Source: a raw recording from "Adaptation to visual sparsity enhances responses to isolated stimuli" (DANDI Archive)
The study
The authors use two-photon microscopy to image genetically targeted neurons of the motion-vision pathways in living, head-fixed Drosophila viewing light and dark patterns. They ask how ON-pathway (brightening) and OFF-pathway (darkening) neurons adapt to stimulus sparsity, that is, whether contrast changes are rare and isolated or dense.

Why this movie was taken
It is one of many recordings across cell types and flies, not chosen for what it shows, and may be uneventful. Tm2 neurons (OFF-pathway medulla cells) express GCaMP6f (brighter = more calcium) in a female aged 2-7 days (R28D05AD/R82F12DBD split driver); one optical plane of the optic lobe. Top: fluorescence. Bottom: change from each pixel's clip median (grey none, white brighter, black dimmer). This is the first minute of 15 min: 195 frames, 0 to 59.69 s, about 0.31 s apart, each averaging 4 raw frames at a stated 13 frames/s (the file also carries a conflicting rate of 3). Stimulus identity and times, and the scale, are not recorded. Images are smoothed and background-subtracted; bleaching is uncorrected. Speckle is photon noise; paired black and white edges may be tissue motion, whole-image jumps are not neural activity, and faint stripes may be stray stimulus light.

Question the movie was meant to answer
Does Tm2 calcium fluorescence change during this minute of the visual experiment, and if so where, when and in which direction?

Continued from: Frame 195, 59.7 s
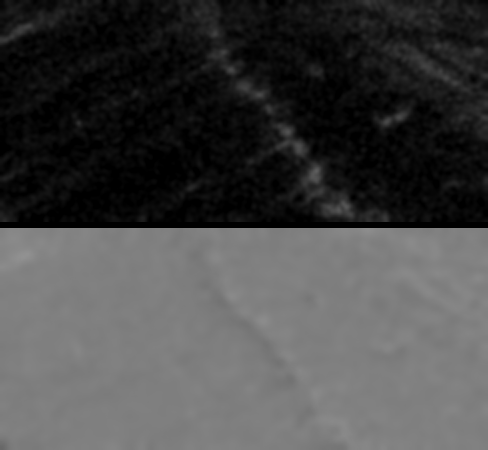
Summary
Tm2 cells form a retinotopic array, roughly one per medulla column. From other work, darkening signalled largely through lamina neuron L2 depolarizes them, and they supply T5, the first direction-selective OFF cells. Here GCaMP6f reports calcium in a beaded band of Tm2 arbors or terminals and in axon-like fibres leading to it.

After a brief far-end pulse at 0.3 s, the band brightened slowly at 2–6 s, with a sudden dip at 4.3 s. A wave crossed it from near to far end at 7.7–8.3 s. From 12.6 s calcium rose again and stayed high in near and middle columns, through an image jump at 13.5–14.5 s, fading by about 25 s; the far end took no part. Brief waves then came at 31.7–32.6 s (strong only at the far end), 36.9–37.5, 43.7–44.6, 48.9–49.8 and 55.7–56.9 s, alternating in direction. By 57.8 s the arbors were at rest.

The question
Yes, Tm2 calcium fluorescence changes, mainly as increases that return to baseline within about a second, in the arbors and several fibres. At 49.2 s, for example, the beads brighten in place while the isolated processes hold, which argues against movement or stray light. The clearest decrease is the dip at 4.3 s from a raised level; no convincing fall below rest appears, since the dark line along the band fits displacement.

Stimulus times are not recorded, but another Tm2 fly filmed over the same first minute shows the same slow rise, the same dip and brief pulses about every 6 s, several within 0.3 s of this fly's and all within about a second. Tm3 cells of the ON pathway in a third fly pulse at similar times and brighten at 4.3 s. The waves and the dip are therefore probably visual. The prolonged episode has no counterpart in those flies. The movie cannot show which contrast drives the cells or test adaptation to sparsity.

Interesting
1. The waves alternate in order. The outermost near-end fibre leads at 31.7, 43.7 and 55.7 s, exactly 12 s apart, with far-to-near waves at 36.9 and 48.9 s. Both other flies also reverse arrival order in several successive pulses. A bar or edge sweeping back and forth across the eye would explain this; because ON and OFF cells both respond, it probably carries both contrasts. I am confident of the order, fairly confident of the cause. Logged stimuli and mapped receptive fields would settle it.

2. After the prolonged rise, the columns that carried it barely answer the 32 s wave (0.2–0.3 times rest above baseline, against 3.4–4.1 at 7.7–8.3 s), answer weakly at 37 s and recover by 44 s. The far end, which did not take part, responds about equally at 8 and 32 s. Column-specific depression or adaptation could explain this, as could a shadow on part of the eye or a focus change; confidence is moderate to low. Repeating the sweep after sustained local darkening, with a calcium-insensitive red marker and a camera on the fly, would test it.

3. At 44 s a fibre begins to fall one frame before the bead it meets, yet both then decay at the same rate; at 49 s they fall together. So faster clearance in axons is not supported. The fibre may belong to a column reached earlier in one direction, or activation may lead in the axon. Confidence is low; faster volumetric imaging of sparsely labelled Tm2 cells could decide.

